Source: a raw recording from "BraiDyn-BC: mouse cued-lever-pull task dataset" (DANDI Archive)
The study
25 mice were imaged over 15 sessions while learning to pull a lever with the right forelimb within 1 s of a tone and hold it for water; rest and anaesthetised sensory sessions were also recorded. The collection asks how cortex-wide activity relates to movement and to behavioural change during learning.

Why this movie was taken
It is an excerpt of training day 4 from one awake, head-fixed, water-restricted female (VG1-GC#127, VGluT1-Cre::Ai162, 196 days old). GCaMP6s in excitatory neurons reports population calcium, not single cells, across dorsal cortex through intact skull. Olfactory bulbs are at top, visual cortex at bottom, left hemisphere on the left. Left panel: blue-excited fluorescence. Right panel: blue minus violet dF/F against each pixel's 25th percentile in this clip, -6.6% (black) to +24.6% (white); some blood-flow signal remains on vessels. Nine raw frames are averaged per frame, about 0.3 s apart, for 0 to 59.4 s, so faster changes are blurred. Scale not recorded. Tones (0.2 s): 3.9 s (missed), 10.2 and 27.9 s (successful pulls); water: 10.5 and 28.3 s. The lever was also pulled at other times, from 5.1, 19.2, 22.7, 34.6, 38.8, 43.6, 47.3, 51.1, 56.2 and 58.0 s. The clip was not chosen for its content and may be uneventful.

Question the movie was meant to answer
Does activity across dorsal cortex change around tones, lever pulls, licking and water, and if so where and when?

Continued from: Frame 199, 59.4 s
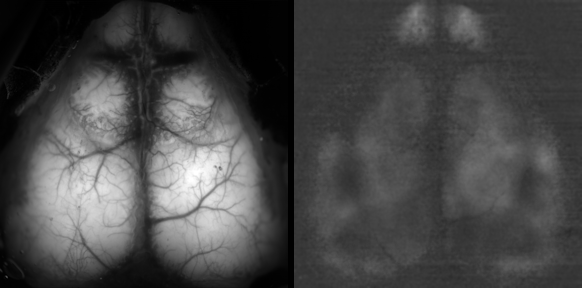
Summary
Dorsal cortex behaves here as linked bilateral networks that cycle between lulls and activity with the mouse's movement. GCaMP6s sums the firing of many excitatory neurons and trails it.

The clip opens at the end of a pull-and-lick bout and quiets by 2.1 s. Frontal and somatosensory cortex then rise around every recorded pull-and-lick bout except that at 34.6 s, when they were already active. In 2 s bins, forelimb somatosensory activity follows the body-movement sensor closely (r about 0.8). Waves often end in paired medial somatosensory patches, probably limb or trunk cortex (21.3, 25.2, 35.7, 48.9 s). Both rewarded bouts show a second wave (15.0–16.5 and 31.8 s) inside long lever pulls (10.5–16.1 and 28.3–33.8 s) with licking.

Frontal and far-lateral cortex, probably whisker areas, give brief four-focus bursts: strong at 43.2, 47.1–47.4 and 57.9–58.2 s, weaker at 8.4 and 54.6 s. Visual and sometimes midline cortex stay active in some lulls (18.9, 27.3, 36.6–38.4 s). Sinus signal brightens with pulling and licking while the image shifts by less than a fifth of a pixel, so a blood signal probably inflates several onsets more than displacement does.

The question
Yes for movement, only partly for the rest. Frontal and somatosensory cortex rise bilaterally within about 1–2 s of most pulls, without consistent left dominance: over twelve pulls the mean left–right difference in forelimb cortex is no larger than chance. Nearly every pull comes with lick contacts, so pulling and licking cannot be separated. Several rises start before the lever (4.8, 43.2, 46.8, 55.5–55.8 s), mostly with or near the first lick, so they may be earlier movement rather than preparation. In other mice, cortical activity predicts self-initiated pulls and limb movements by seconds (PMC9671502).

The missed tone at 3.9 s draws no cortex-wide response by 4.5 s; a small posterolateral spot had begun to appear before it. In the rewarded trials tone, pull, licks and water overlap within about 0.4 s. Unrewarded bouts show that neither tone nor water is needed. A separate water effect cannot be resolved from two rewards and 0.3 s averaging.

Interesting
1. Frontal and far-lateral cortex burst together, with varying side bias, sometimes with no pull or lick (8.4, 54.6 s). The left far-lateral focus lies where right whisker stimulation drove this mouse's cortex under anaesthesia, so whisking or facial movement is my best guess. I am fairly sure of the pattern, less of its cause. Some GCaMP6 lines show brief, large, bilateral epileptiform events in frontal and somatosensory cortex (PMC5604087), which should be excluded. Test with whisker video, electrical recording and local silencing.

2. Visual and sometimes midline cortex oppose somatomotor cortex in some lulls (18.9, 27.3, 36.6–38.4 s), two of them with little body movement. This could be a quiet-wakefulness state. It is not a general rule: most lull frames lack it, and visual and frontal signals correlate weakly and positively over the clip. Test against pupil size and face movement over many sessions.

3. The olfactory bulbs are dimmer during licking (about 2%) than outside it (about 5%) and often brighten as a bout ends (7.2–7.8, 41.7, 48.9 s), though not always: they peaked at 34.5 s. Licking and sniffing may alternate. I am moderately sure of the tendency and unsure of the mechanism. Test by recording respiration, controlling odour and checking blood signals in the violet channel.

